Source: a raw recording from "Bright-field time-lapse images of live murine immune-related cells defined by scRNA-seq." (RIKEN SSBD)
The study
The depositors filmed single live mouse cells without labels, then isolated each with an automated cell picker and profiled it by single-cell RNA sequencing, which gave its type. One set covers three cell lines (T cell, leukemia, hematopoietic progenitor); another covers primary blood CD4+ T, CD8+ T and B cells.

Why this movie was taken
It is one of many recordings linking the appearance of a live cell to its sequenced type; it was not chosen for any event. The cell is assigned to the hematopoietic progenitor line; the three lines were imaged as a mixture (inferred from the file name). No treatment or stimulus is recorded; medium, temperature and substrate are unknown. Greyscale transmitted light, Nikon Ti2-E inverted microscope, 20x objective, one focal plane; brightness is optical contrast and depends on focus, not a reporter. 30 frames, 1 min apart, 0 to 29 min, none dropped or averaged. The field is 32 x 32 µm, enlarged 4x to 0.08 µm per pixel, with fixed contrast. The crop appears to be re-centred on the cell in each frame (inferred), so travel cannot be read.

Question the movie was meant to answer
What do the outline, size and internal texture of this unlabelled cell look like over 29 min, and do they change?

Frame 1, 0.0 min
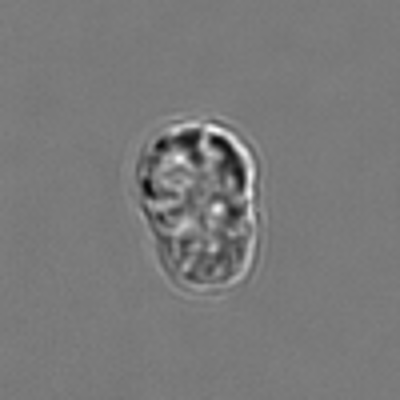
This is a single mouse haematopoietic progenitor, a blood-forming precursor that normally proliferates and grows in suspension or only loosely attached. In such cells a large nucleus fills much of the volume, leaving a modest cytoplasm of mitochondria, vesicles and granules. Beneath the membrane, an actomyosin cortex sets the shape: uniform tension rounds the cell, while uneven tension or local actin assembly elongates it or pushes out bulges. With no stimulus recorded, the movie probes baseline behaviour, namely how far the cortex and organelles remodel over half an hour in a cell whose identity is later read from its RNA.

The cell starts out elongated rather than round, about 13 by 9 µm, with a broad end, a slight waist and a narrower end, so its cortical tension is probably uneven along its length. Its edge is continuous and smooth, without visible blebs or thin protrusions, which argues against overt death. The interior is coarsely textured by refractive differences, with finer grain in the narrow end, perhaps organelle-rich cytoplasm behind a nucleus in the broad end, though no nuclear boundary is clear. The asymmetry could reflect migratory polarity with a trailing uropod; the waist could also mean division or two touching cells. One frame cannot decide.

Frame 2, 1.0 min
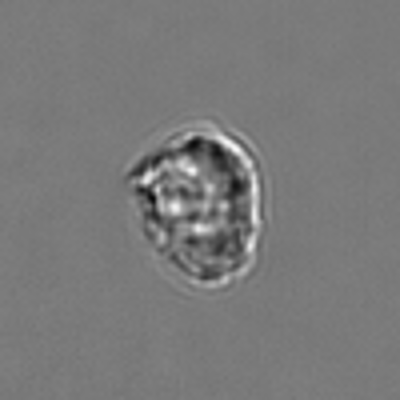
The progenitor is actively reshaping its cortex: within a minute it draws the flank of its broad end into a pointed corner, roughly 1–2 µm beyond the former curve. A pressure-driven bleb would normally be rounded and clear, whereas this tip is tapered, with straight sides and textured material reaching its base. Local actin assembly pushing the membrane out is therefore likely, though a small adhesion holding that point while the cortex contracts around it could give the same shape.

The rest of the body shortens slightly and broadens, and the waist gives way to a convex opposite edge. Losing the waist so quickly weakens the division and two-cell readings from the first note and favours a transient cortical indentation, although the cell may also have rolled. The internal granules and vesicles have changed arrangement too, as expected if cytoplasm moves with the cortex, but a one-minute gap and possible focus drift prevent tracking individual ones.

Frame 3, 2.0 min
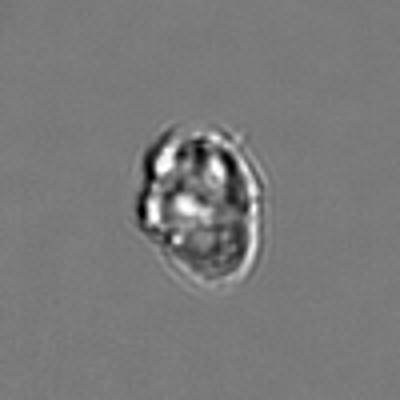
The progenitor pulls back its pointed corner within the minute, bringing that flank in by about 1 µm, and the same flank now carries two blunt lobes, each about 2–3 µm long, with a shallow notch between them. Actin networks in other blood cells turn over within seconds to a minute, so a short-lived protrusion replaced by new ones fits this timing. Release of a small adhesion would also let the tip recoil. The lobes could be actin-rich ruffles or low, pressure-driven bulges; their strong edge contrast suggests thick or raised margins, though a focus shift could add to it.

The opposite flank stays smooth and convex, so remodelling is concentrated on one side, hinting at cortical polarity. The notch is one-sided, unlike a cleavage furrow. Coarse, strongly refractile material occupies the lobed half, while the narrower end remains finer grained, as at the start, suggesting that this regional organisation persists while individual organelles rearrange.

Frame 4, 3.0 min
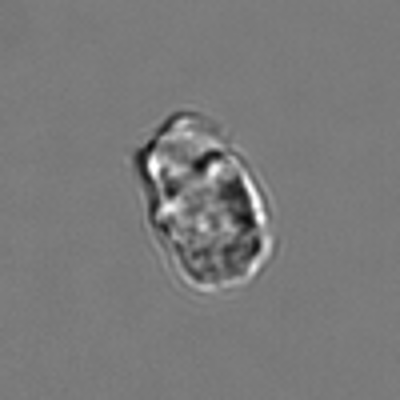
The progenitor now extends the end of its lobed half as a broad, pale cap about 3 µm deep, stretching from about 13 to 14–15 µm long as it narrows slightly. The cap has few coarse granules and a dark, curved boundary partly separates it from the granular body. Actin-filled pseudopods of other blood cells exclude organelles in this way, so this is probably a leading protrusion. A bleb, inflated by pressure where the membrane leaves the cortex, could look similar; later filling or retraction may help distinguish them.

Of the two flank lobes, the one nearer the cap persists as a blunt corner while the other flattens, so protrusion may be shifting from the flank to the end. The opposite end broadens and gains a slight shoulder rather than tapering into a uropod. The strongest refractile patches have faded and granular texture spreads through the body, weakening my earlier suggestion of stable regional organisation; flattening, rolling or a focus change could contribute. Re-centring hides whether the cell is migrating.

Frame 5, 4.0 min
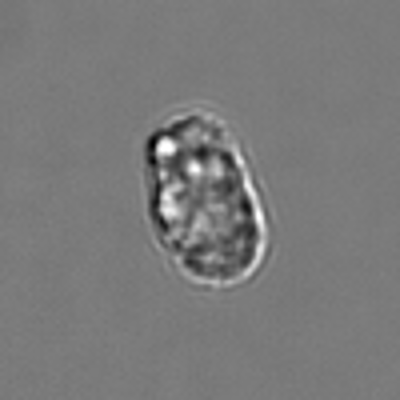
The progenitor keeps its end cap for a second minute instead of withdrawing it, so this protrusion has outlasted the pointed corner. The cap stays about 3 µm deep, but its interior now carries fine mottling and a few small grains, while a dark, broken band still marks its base. Organelles or denser cytoplasm are probably entering it, as happens when either a pseudopod matures or a bleb rebuilds its cortex and fills. The partial filling therefore does not separate the two readings.

The blunt corner beside the cap rounds into a knob around a strongly refractile spot about 1.5 µm across. This may be a thick, curved ruffle or bulge acting as a small lens, or a vesicle beneath it; focus could exaggerate it. The opposite end loses its shoulder and becomes smooth and convex, suggesting more even cortical tension there. Overall length stays near 14 µm, so remodelling is again concentrated at the cap and its adjoining flank, supporting short-term polarity without showing migration.

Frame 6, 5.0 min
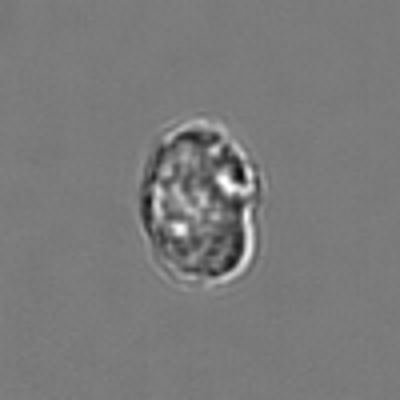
The progenitor loses its end cap and builds a new bulge on the flank that had stayed smooth, so the active region of its cortex has shifted or the whole cell has rolled. The capped end is now rounded, with granular texture reaching almost to its margin and no dark band across its base. Length falls from about 14 to 13 µm, so the cap probably both retracted and filled with cytoplasm, which still does not separate pseudopod from bleb.

The refractile knob has gone, leaving that flank smoothly convex. Across the cell, a low lobe with a strongly refractile crescent about 3 µm long ends at a shallow notch. This could be a new ruffle or fold curving the membrane, or the old knob carried round by rolling; focus may exaggerate its contrast. Either reading weakens my earlier inference of polarity lasting several minutes. The notch remains one-sided, so it gives no support for cleavage.

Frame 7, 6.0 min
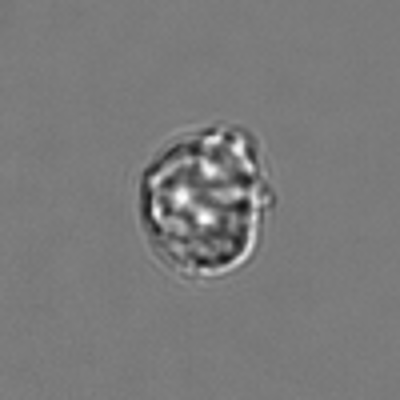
The progenitor contracts toward a rounder form while its protrusive activity breaks into smaller sites. The body shortens from about 13 to just under 12 µm with little change in width, and the flank beside the old cap flattens obliquely. Cortical contraction could do this, but tilting of an elongated cell would also shorten its outline.

The refractile crescent is gone. A blunt lobe about 4 µm wide, edged with refractile patches, now occupies the adjoining corner, perhaps the same ruffle shifted or a new one. Where the notch lay, the cell carries a small knob projecting about 1–1.5 µm. Its rounded, fairly clear form suits a small bleb, though a short actin protrusion or an attached particle is possible; one isolated knob is not evidence of apoptosis. With the notch filled, a furrow is still less likely. Several distinct refractile spots inside may be vesicles or lipid droplets, but focus may have sharpened them.

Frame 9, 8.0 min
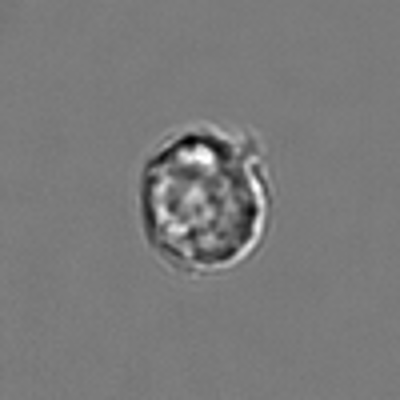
The progenitor resolves its corner lobe into fine ruffling, then smooths and rounds further, as if cortical tension is evening out. At 7 min several bead-like bumps under 1 µm crowd the end that carried the lobe; by 8 min they have given way to a smooth, dark-edged margin with a thin pale rim outside it. Short-lived actin ruffles folding back into the cortex would fit, and the outline shortens to about 11 µm, although rolling could contribute.

A small knob is still present at 7 min, but about 3–4 µm closer to the ruffled end, and at 8 min a faint tuft beside a shallow notch occupies that shoulder. If these are one structure, rolling or cortical flow carried it, and its persistence weakens my small-bleb reading in favour of a membrane tag, fine protrusion or attached particle. The scattered refractile spots are replaced by one patch, about 3 µm wide, beneath the smoothed end: perhaps clustered vesicles, or lensing by the curved surface.

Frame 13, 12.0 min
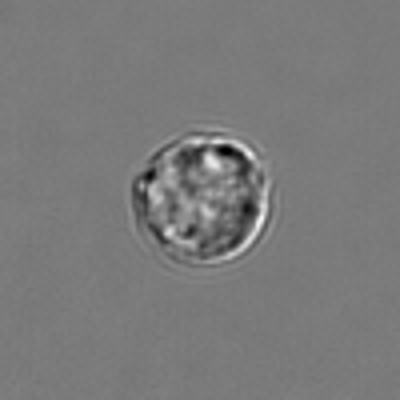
The progenitor ends this interval nearly circular, about 11 µm across, but its cortex stays active on the way. At 9 min the tuft on its shoulder is gone and the flank there lies flat. By 10 min that region is drawn into a corner bearing a thin, forked process about 2–2.5 µm long. This shape favours an actin-supported spike, folded ruffle or membrane tether over a bleb, though attached debris remains possible. At 11 min the process is no longer visible and the body turns angular, with a thick refractile crescent under the opposite flank. A minute later both corner and crescent have subsided, suggesting more even cortical tension.

A small step at 11 min and a low nub at 12 min lie successively farther round the edge, so one tag carried by rolling could explain them, as could separate brief protrusions. My 8-min view that tension was simply evening out was premature. Rounding could be rest or early mitosis, but no chromosome plate or furrow is visible.

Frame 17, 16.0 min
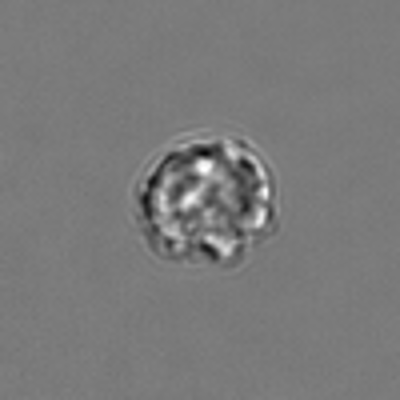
The progenitor does not settle into rest: it folds its surface again, rounds briefly, then breaks one side into lobes. At 13 min a seam crosses the cell from a small notch to a pale bulge opposite, and one half carries paired refractile bars about 3 µm long. A furrow or chromosome plate would normally persist, but by 14 min the bars are gone and only one notch, about 1–2 µm deep, remains; by 15 min it has closed. A transient ruffle or fold on the upper or lower surface is likelier, which weakens my early-mitosis suggestion.

At 15 min the nearly round cell bears a bright knob and, opposite it, a faint tuft. A minute later the tuft's side and neighbouring flank carry several lobes 2–3 µm wide, separated by clefts. Their texture and refractile edges suit actin ruffles, though partly filled blebs are possible. The projected area hardly differs from that at 12 min, about 81 against 83 µm², so the cell reshapes without measurable loss of size. Apoptotic blebbing cannot be excluded, but earlier folds resolved within minutes.

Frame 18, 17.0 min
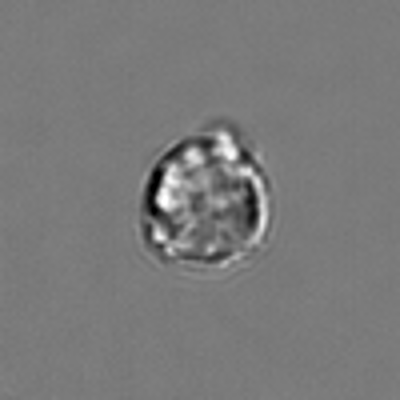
The progenitor takes its lobes back within a minute and pulls that side into a smooth, convex curve, so the cortex has regained more even tension there. Only a small refractile fold, with a shallow cleft beside it, remains at one end of the formerly lobed region. This fast recovery fits ruffles folding back or blebs rebuilding their cortex and retracting; in other cells bleb retraction takes about 1–2 min (PMC4632591). It weakens the apoptotic reading, as does a projected area that rises slightly, from about 81 to 85 µm², instead of shrinking.

Roughly opposite, the cell now bears a single blunt nub projecting about 1 µm, with a strongly refractile base. Protrusion may have switched sides, or rolling may have brought an existing lobe or tag to the edge. Refractile patches now lie mainly beneath the margin, around a finer-grained centre. This could be a central nucleus ringed by vesicles, but no nuclear boundary is clear, and edge curvature or a focus change could produce the same pattern.

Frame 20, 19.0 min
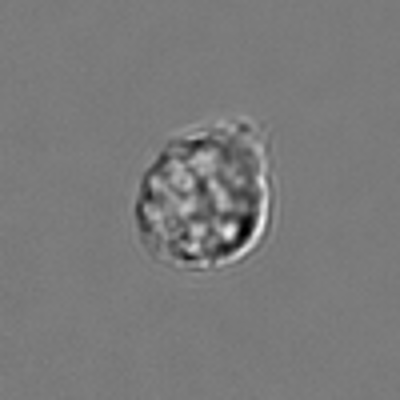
The progenitor replaces its blunt nub with a broader, thinner protrusion on the same shoulder, so this patch of cortex stays active while the protrusion changes form. At 18 min the nub is no longer distinct; the outline turns angular and a faint fringe borders the neighbouring flank. By 19 min that shoulder extends as a pale, finely mottled corner reaching about 2 µm beyond a dark curved boundary, while most of the remaining edge rounds again. Its low contrast and uneven margin suit a thin actin ruffle or small pseudopod, resembling the earlier end cap, though a partly filled bleb is possible.

The peripheral refractile patches first persist as a row along one flank, then give way to blotches spread through the body. This weakens my suggestion of a central nucleus ringed by vesicles; cytoplasmic mixing, rolling or a focus change could explain it. The outline lengthens to about 12 µm, arguing against progressive shrinkage and further weakening the apoptotic reading.

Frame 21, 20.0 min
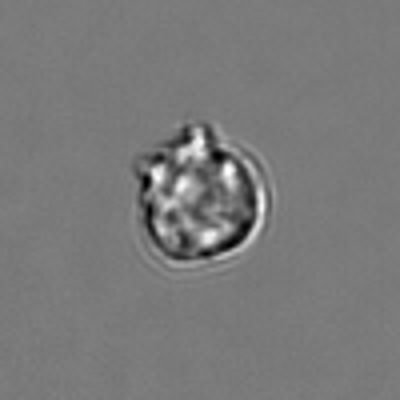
The progenitor withdraws its thin corner within the minute and draws that shoulder smooth, while a thick, blunt stub now rises from the neighbouring flank, which had been nearly flat. The stub is about 2 µm long and wide, with a strongly refractile core continuous with the cell body. A smaller knob projects about 1 µm from the far end of the same flank, leaving a flattened stretch between them. This could be new actin-driven protrusion beside a retracting one, or the old ruffle folding up and being carried round by rolling. The stub's filled, steep-sided form fits a folded ruffle better than a fresh, clear bleb, though a partly filled bleb remains possible.

Away from this flank, the cell keeps a smooth, convex edge, so its protrusions are again confined to one side. The body tightens to about 10 µm across, reversing the 19-min lengthening, as expected if the thin corner was reabsorbed. Fewer, stronger refractile patches and a darker rim suggest rounding up, but a focus change could produce both.

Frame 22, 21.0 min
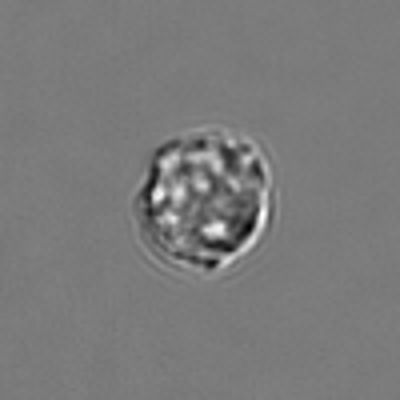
The progenitor takes in both its stub and its knob within the minute, leaving that flank low and gently scalloped, and it starts to push out the opposite side, which had been smooth. There a thin, pale margin reaches about 1 µm beyond a dark curved boundary and ends in a small pointed corner. As with the 19-min protrusion, the low contrast and taper suit a thin actin sheet or ruffle better than a rounded bleb. My 20-min note on one-sided activity therefore described only a brief state.

A strongly refractile patch about 2 µm wide lies near the new margin in almost the same place as before. If it is the same vesicle cluster, the cell has not rolled far, which favours local retraction and new protrusion over old structures being carried round. Elsewhere the patches break into smaller spots, through organelle mixing or a focus change. The projected area stays at about 87 µm² across the minute, as expected if the cell only shifts cytoplasm and membrane from one side to the other without net gain or loss.

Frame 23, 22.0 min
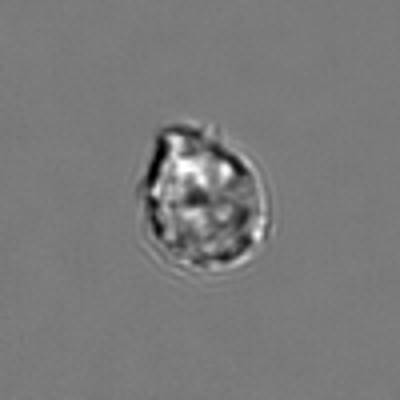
The progenitor changes from nearly circular to pear-shaped as it draws one end into a blunt snout about 3 µm wide, bounded on one side by a straight, steep flank. Refractile cytoplasm runs into the snout and gathers behind it, so this is not a fresh, organelle-free bleb. Local actin pushing, or cortical contraction squeezing cytoplasm toward that end, could produce it. The cell narrows to about 9–10 µm while lengthening only slightly, which suits such squeezing, although rolling could bring a different profile into view.

The thin margin from 21 min has largely been taken back, leaving a faint trace on the flank, while the far end is smooth and rounded. Beside the snout stands a pale tuft about 1 µm long, either a fine protrusion or the recurring surface tag. The refractile cluster used to argue against rolling is no longer recognisable where it lay, so that argument is weaker, though organelle mixing or a focus change could also hide it.

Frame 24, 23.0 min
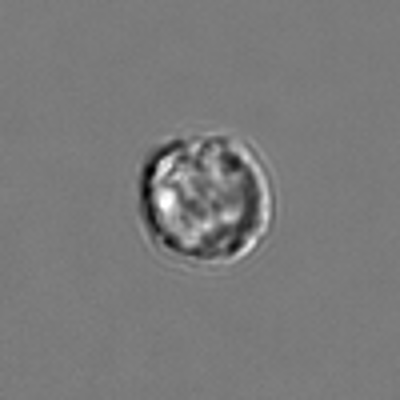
The progenitor takes its snout back within a minute and returns to a nearly circular outline about 10 µm across, so the cortical imbalance that made it pear-shaped was brief. The body shortens by roughly 1–1.5 µm and widens slightly, as expected if the snout's cytoplasm flowed back when tension evened out. A tilt that turns the snout toward or away from the viewer could look the same. Where the snout stood, the edge keeps only a faint break beside a small curved fold about 2 µm wide, perhaps its collapsed, ruffled remnant. The neighbouring tuft is no longer visible, through retraction or rolling.

The strong refractile material behind the snout has dispersed, leaving a finer-grained centre and one bright patch under a flank. This fits cytoplasm redistributing, though a focus change could contribute. As in earlier round phases, no furrow or chromosome plate is visible, and rapid recovery without shedding fragments again argues against apoptosis.

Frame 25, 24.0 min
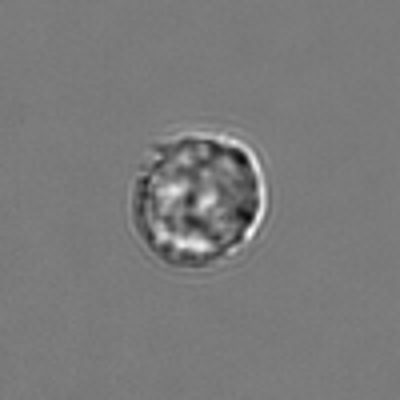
The progenitor stays nearly circular but spreads a thin margin along one flank, so its cortex is active again within a minute of rounding up. A mottled border about 1 µm wide now lies outside a second, inner boundary and continues around the adjoining end, while the opposite side keeps a single smooth edge. This could be a low actin ruffle seen side-on, or membrane lifted slightly off the cortex as a shallow bleb. Its small dark grains favour the ruffle, though focus or tilt might exaggerate the double contour.

Where this border stops, a frayed tuft about 1–1.5 µm long projects, while the 23-min fold has smoothed away. A refractile bar about 3 µm long has appeared beneath the neighbouring end as the bright flank patch weakens. Rolling in one direction could account for both shifts, but new ruffling and vesicle redistribution could too. The outline remains close to 10–11 µm, giving no sign of shrinkage.

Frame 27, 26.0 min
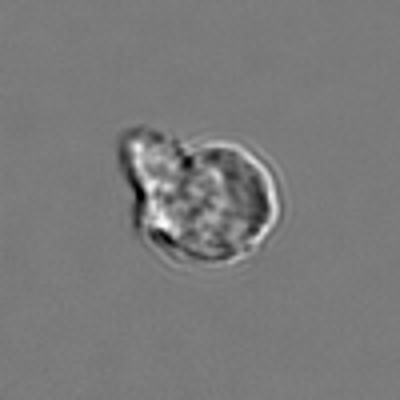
The progenitor rounds up briefly, then drives out its largest protrusion so far within a minute, so the quiet outline was a pause in cortical activity. At 25 min the thin margin has mostly shrunk back, and refractile material forms a crescent about 4 µm long beneath that flank, while only a faint tuft lies outside. By 26 min a blunt lobe about 4–5 µm long and wide rises from the adjoining shoulder. Granular texture continues into it from the body, and a refractile band runs along its flank.

Cortical contraction probably squeezed cytoplasm through a weak or actin-assembling patch, making either a pseudopod or a bleb that filled fast. The body stays about 10 µm across, as it could if the lobe takes only about a tenth of the volume. Rolling may also have exposed a lobe hidden above or below. Indentations flank its base, but its small size and sudden appearance, without a visible chromosome plate, make cytokinesis unlikely.

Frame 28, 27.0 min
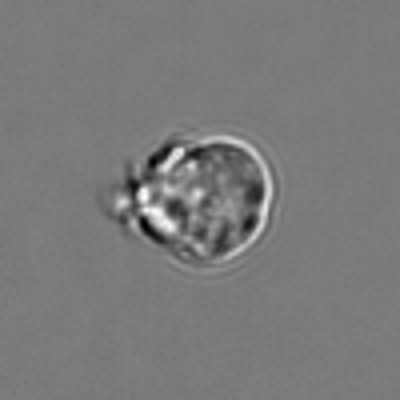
The progenitor takes back much of the filled part of its large lobe within a minute, so even the biggest protrusion of the movie is already changing form. Where the lobe stood lies a strongly refractile bar, and the active side now tapers to a blunt end about 40 degrees farther round, beside a second bar; the bars are about 2.5–3.5 µm long. The filled end reaches about 6 µm from the body's centre, against 8 µm for the lobe, but a blurred, frayed tuft extends about 2–2.5 µm beyond it, so the overall reach has hardly shortened. Contraction probably drew cytoplasm back and left surplus membrane in folds and a ragged remnant. In neutrophil-like cells most pseudopods disappear by collapsing into a tangle of filopodium-like strands after about a minute (PMC5614560), which would fit. The lobe may also have tilted out of focus, or the tuft may be the recurring surface tag brought round by rolling.

The opposite margin stays smooth and rounded, as at 26 min, so protrusion and folding remain confined to one side. With its tuft, the tapered end resembles a uropod, but re-centring hides whether it trails during migration. The rounded body remains about 10–11 µm across, and the indentations beside the lobe have not become a furrow, further weakening cytokinesis. Detachment of a fragment is not evident.

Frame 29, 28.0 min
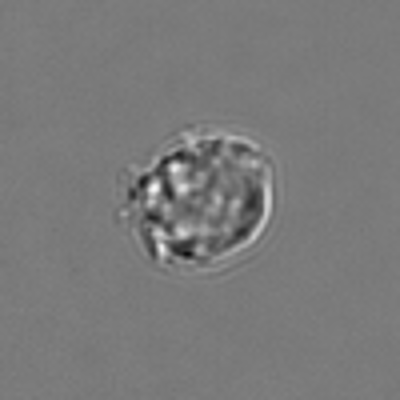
The progenitor broadens its tapered end and absorbs most of the folded surface there within a minute, so the uropod-like shape was another passing state. The two refractile bars break up into separate spots about 1 µm across, apart from a short bar at one corner. This fits surplus membrane unfolding as cytoplasm refills that end, with vesicles perhaps contributing some spots, although tilting or a focus change could also alter the pattern. The frayed tuft shrinks to a faint fringe and one small dot about 1 µm outside the edge; whether the dot is still tethered, a shed fragment or debris is unclear.

The formerly smooth far side now has a break in its rim at one shoulder and a straighter margin, while a pale knob under 1 µm high stands on the flank between. Small ruffles are therefore probably forming beyond the active end, unless rolling brought them into view. The body stays about 10–11 µm across, without progressive shrinkage or a furrow.

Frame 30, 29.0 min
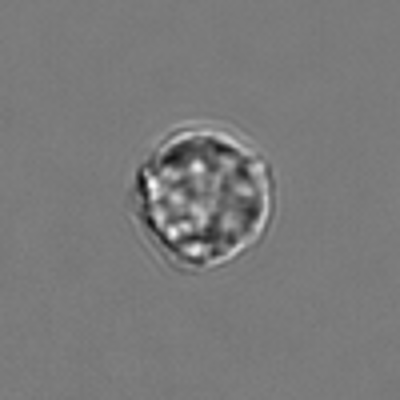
The progenitor rounds up once more, drawing in the blunt active end until the cell is nearly circular, about 11 µm across. The fringe there is gone, leaving a refractile bar about 2.5 µm long pressed against the margin and a flattened flank beside it, probably surplus membrane folded onto a contracting cortex. The outlying dot is no longer visible; retraction, drift or defocus could explain that. The knob has also gone and its flank is smooth, so the wider ruffling suggested at 28 min did not develop, although one shoulder keeps a refractile patch. Inside, spots about 1 µm across are more widely scattered, through vesicle mixing, rolling or focus change.

Over 29 min the cell goes from elongated to round with repeated, mostly minute-scale protrusions. Its projected area ends about 10% below where it began, roughly 88 against 97 µm². That is the fall expected if a 13.6 by 9.4 µm elongated cell rounds up at constant volume, so it is not evidence of shrinkage, though thickness and true volume remain unknown. Neither division nor apoptosis is seen, and this roundness may be another pause.

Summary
A haematopoietic progenitor sets its shape through its actomyosin cortex: contraction rounds the cell, while local actin assembly or cortical weakness lets patches push out. Those mechanisms are known from other cells; no molecule was labelled here. This cell began elongated, about 13.6 by 9.4 µm, and kept remodelling its surface. It put out a pointed corner at 1 min, lobes at 2 min and a pale end cap at 3–4 min that retracted or filled by 5 min. It shortened from 6 min and was nearly circular from about 9 to 12 min, apart from a forked process at 10 min and an angular phase at 11 min. It then folded at 13 min and became multilobed at 16 min. Those lobes were gone by 17 min. Thin corners, stubs and a snout followed at 19–22 min, with rounding at 23 min. The largest lobe, 4–5 µm long, appeared at 26 min, gave way to a taper with a frayed tuft at 27 min and was largely gone by 28 min. The cell ended nearly circular, about 10–11 µm across. No furrow persisted, and progressive shrinkage or fragmentation was not evident, so neither division nor apoptosis is supported.

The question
Partly answered. The outline clearly changes: the cell is elongated at 0–5 min (width about 0.6–0.8 of length), nearly circular at 9, 15, 23 and 29 min, with brief protrusions between. Its length falls from about 13.6 to 11.4 µm while its width rises from about 9.4 to 10.4 µm. Projected area is about 96 µm² at 0–4 min, dips to about 78–86 µm² at 9–16 min, rises to 97 µm² with the 26-min lobe and ends near 88 µm². Rounding at constant volume accounts for most of this fall; the lowest value, at 15 min, is about 9% below that expectation, which focus or a taller cell could explain. The interior stays granular, but its pattern is largely rearranged from one minute to the next. Whether organelles truly redistribute is unresolved, because rolling and focus could do the same, and a fixed shading from one side helps make the bright and dark bands at the margin. True volume, nuclear position and migration cannot be read. Three sibling progenitors also reshape from minute to minute, one of them only mildly, but none becomes as elongated as this cell.

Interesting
1. The rounding may be real contraction at near-constant volume. An elongated cell of this size turned end-on should look about 9 µm wide, yet the final outline is 10–11 µm, and the 10% fall in projected area matches the 11% predicted for rounding without volume loss. Confidence is moderate, since this assumes a circular cross-section. Volumetric imaging, with and without a myosin inhibitor, would test it.

2. Most protrusions appear in a single frame, so they last under 2 min. Pseudopods of neutrophil-like cells last about 60 s (PMC5614560) and bleb retraction takes about 1–2 min (PMC4632591), so timing alone does not separate the two. The sites vary, but edge movement is about twice as strong on the most active side of the cell as on its quietest side, a ratio larger than in the three siblings; a weak lasting bias is therefore possible. Confidence is high for brevity, low for mechanism and for the bias, because the cell may roll. Imaging actin and membrane markers every second would separate ruffles from blebs; a fixed surface mark would reveal rolling.

3. A frayed tuft recurs (8, 15, 22, 24, 25 and 27 min). It could be a persistent membrane tag or attached particle carried round by rolling, or repeated new ruffles. Siblings also show brief frayed or beaded fringes, and pseudopods of neutrophil-like cells often end as a tangle of thin strands (PMC5614560), which favours repeated ruffling. Confidence is low to moderate. Membrane dye with faster imaging in depth would test it.

